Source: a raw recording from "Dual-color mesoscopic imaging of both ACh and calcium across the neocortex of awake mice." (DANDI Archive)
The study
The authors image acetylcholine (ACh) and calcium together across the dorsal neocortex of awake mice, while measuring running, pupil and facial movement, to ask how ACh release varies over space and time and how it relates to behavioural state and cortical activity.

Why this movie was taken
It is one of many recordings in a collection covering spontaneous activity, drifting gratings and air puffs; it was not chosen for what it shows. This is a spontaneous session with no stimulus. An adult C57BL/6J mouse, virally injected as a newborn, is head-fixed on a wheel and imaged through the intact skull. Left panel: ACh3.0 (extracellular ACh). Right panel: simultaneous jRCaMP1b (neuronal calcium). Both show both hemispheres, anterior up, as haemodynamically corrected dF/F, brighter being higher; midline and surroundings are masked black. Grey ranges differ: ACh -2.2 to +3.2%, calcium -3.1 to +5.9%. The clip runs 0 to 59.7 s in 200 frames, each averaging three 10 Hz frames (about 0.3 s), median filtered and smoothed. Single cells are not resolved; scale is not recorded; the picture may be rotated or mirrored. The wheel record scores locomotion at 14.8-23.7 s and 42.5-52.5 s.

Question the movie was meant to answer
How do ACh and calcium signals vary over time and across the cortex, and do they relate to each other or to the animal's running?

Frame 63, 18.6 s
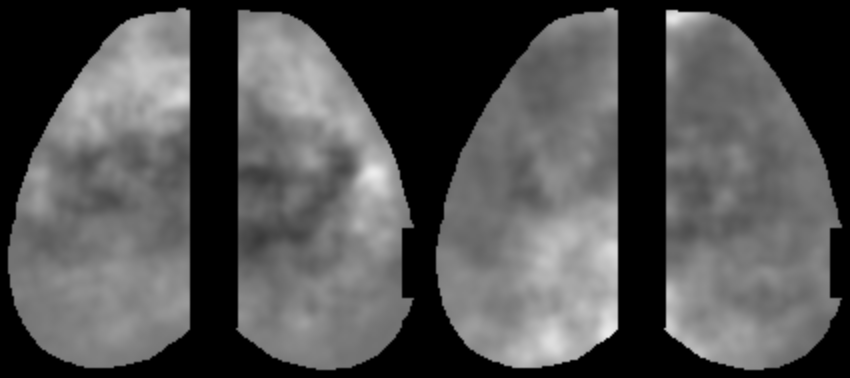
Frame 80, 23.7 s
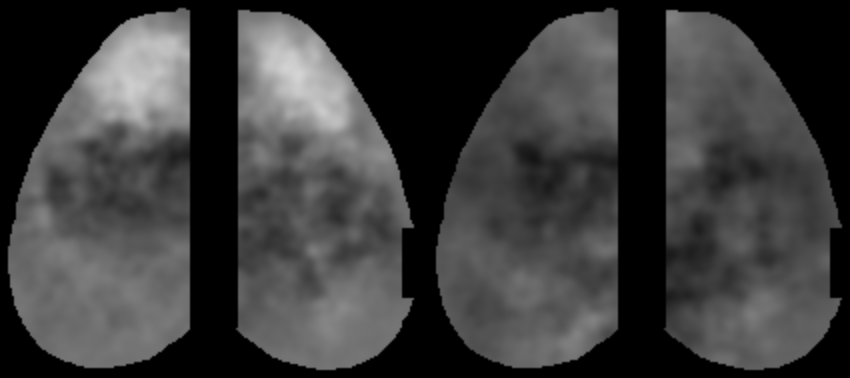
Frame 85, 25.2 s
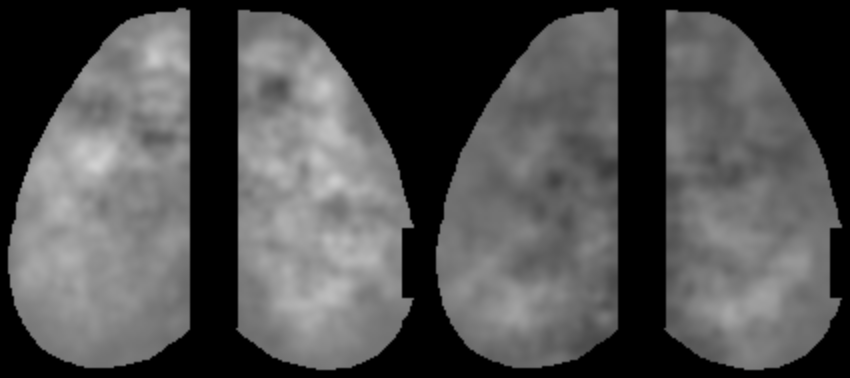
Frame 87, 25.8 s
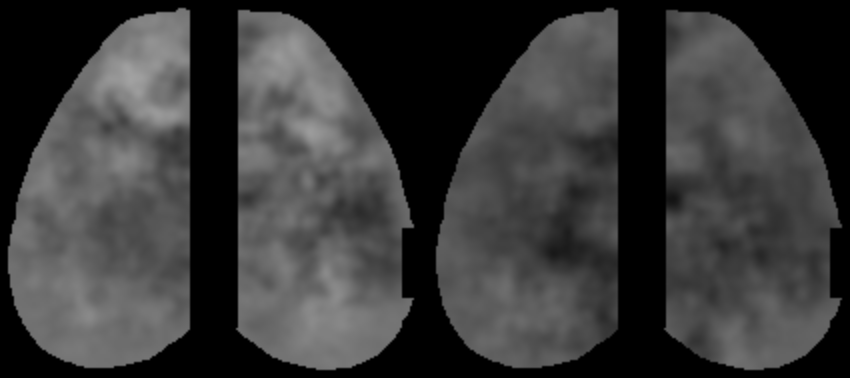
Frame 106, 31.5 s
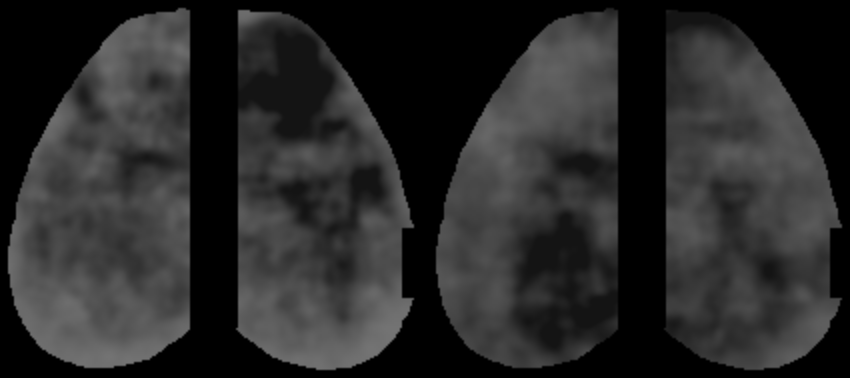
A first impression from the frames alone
One lateral site is an ACh hot spot in both runs and a focal ACh low between them. Frames: a compact patch stands out high at 18.6 s and 45.9 s, about 3.5-4 s into each run, and is still high at 47.7 s, while nearby central ACh is lower. Roughly the same place is focally low at 30.6, 39.0, 56.1 and 59.7 s, reaching the display floor at 56.1 s. Calcium shows no clear match either way. The notes treat the lows as passing vessel effects and do not link them to the run-time highs. Inference: this may be a local cholinergic domain with unusually large swings, perhaps tied to whisking, or a patch of high sensor expression. A surface vessel whose diameter follows running would also give both signs at one spot, and absorption should affect the green sensor more than the red one. The low at 56.1 s shifts with time, so identity of place is approximate.

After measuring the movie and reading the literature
A side-of-cortex spot that swings with running
In both runs of one mouse, a small spot at the side of the cortex kept a high acetylcholine-sensor signal after its surroundings fell back, and it sat slightly low at rest, but this clip cannot tell local acetylcholine from an uncorrected blood-vessel effect.

Limits first: this is 2 of 2 runs in 1 of 3 mice, and the tests that would name the cause (raw 395 nm trace, vessel image, whisker motion, more running bouts) could not be run.

The first reader saw one lateral site light up in both runs and go dark between them. The pixels bear this out, the highs better than the lows. In the right-hand hemisphere of the ACh panel a small patch departs from its neighbourhood more than almost any other place (99.998th percentile; above all 545 grid sites for slow contrast). Mapped from each run alone its centre is (373,174) and (369,175), which 57 of 4095 shifted window pairs match. Local contrast is +0.76% in running and -0.40% at rest. Calcium shows no local match (r = 0.08).

Three corrections matter. First, the patch does not switch on late: it rises with surrounding cortex at onset, then stands out about 3.3 s later because the surroundings fall and it does not. Second, high and low are one swing, because the clip mean is about zero there (-0.06%). The patch is the regional maximum in 35 of 49 sustained-run frames but the regional minimum in only 42 of 119 rest frames; of the listed lows, 131 coincides, 106 and 200 nearly, 103 and 188 do not. Third, there is a weaker mirror focus (r = 0.74).

Extra sensor does not explain it: fast fluctuations match the neighbours (slope 0.90) while slow ones are exaggerated (1.69; robust to spot size and filter). Two accounts survive. A cholinergic one: the spot sustains its signal like frontal cortex (r = 0.90) and has a mirror partner. A vascular or optical one: a slow, lopsided, green-only effect fixed in one mouse. Three running clips from two other mice show nothing there; in this mouse's still clips the same place is a hole in ACh surges; and pupil dilation after the puff does not evoke it. Yet a prompt run response also fits the kinetics.

Running changes blood volume in barrel-region vessels over seconds (PMC11931294), and GRAB-ACh3.0 mixes ACh and haemodynamic effects at locomotion onset (PMC12119086). The source paper could not be opened; the record states only general heterogeneity.

I put a haemodynamic or optical residual at about 50% and a local cholinergic time course at about 35%; the novel island reading is at 25%. The observation is confirmed; the cause is undecided.

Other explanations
1) Local sustained cholinergic time course in lateral, perhaps orofacial or anterior barrel, cortex; about 35%. For: sustained-to-onset ratio 0.85, like frontal 0.90/0.84, not annulus 0.45 or parietal 0.27; mirror partner. Contrast follows pupil here, r = 0.73. Against: 0 of 2 other running mice, no calcium match, no contrast with non-running arousal. Area name inferred from position only.
2) High sensor expression; under 5%. Gain should scale fast and slow alike; fast slope is 0.90. dF/F also normalises baseline (established knowledge).
3) Brain motion over a fixed edge; about 5%. A dark patch lies beside the bright spot near (337,161) in frame 61, but calcium has no matching local signal and the excess is sustained. Motion was not corrected by the movie makers and was not measured directly.
4) Chance patch; under 5%. Split-run places agree within about 4 px (57 of 4095 shifted pairs do as well), but n = 2 runs and shift p = 0.03.
5) The surroundings dip and the spot is spared: true as description (annulus falls by over 1% after onset), but does not name the cause.

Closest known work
NEAREST OPENED: PMC12119086, passages. Two-photon and widefield GFP show locomotion-linked haemodynamic signals over dorsal cortex; two-photon GRAB-ACh3.0 at locomotion onset is about threefold above GFP or vessel signals and is judged a mixture; isosbestic correction can be hard to implement accurately. Same: ACh and blood effects mix in this sensor family during running. Different: no focal lateral site, and 395 nm correction was used here. Left as new: only one spot in one mouse with a slow-only excess in 2 of 2 runs.
PMC11931294, passages opened: after running onset total haemoglobin rises in barrel-region pial vessels, increasing from about 2 s, after an early fall in draining veins. No ACh sensor.
PMC10238096, passages opened: cholinergic axons carry a broad state signal with some heterogeneity, and it warns about inferring decorrelation in walking. Axons, not a mesoscale spot.
PMC13251989, passages opened: regionally different ACh to sound by photometry.
Lohani et al. 2022 (PMC10661869): not openable.

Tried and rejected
Sensor gain: rejected by fast v slow slopes. Chance place: unlikely by split-run mapping. Matching calcium focus: none. Non-running arousal as driver: not supported by the puff clip. Pupil coupling in movie 130 peaks at (368,179) but r is 0.19, so not counted as a repeat; in 131 it is -0.24.
PROCESSING: dF/F against a whole baseline forces a run-high spot to read low at rest, so the pairing of signs is partly arithmetic. Smoothing (3x3 median, 2 px) sets a minimum patch size but cannot place it at one spot in both runs. The authors' haemodynamic regression could create or leave it and cannot be checked here. Clipping affects the depth of lows (46-90% of spot pixels in 103, 106, 188; 0% in 131). A one-minute excerpt holds two runs only.

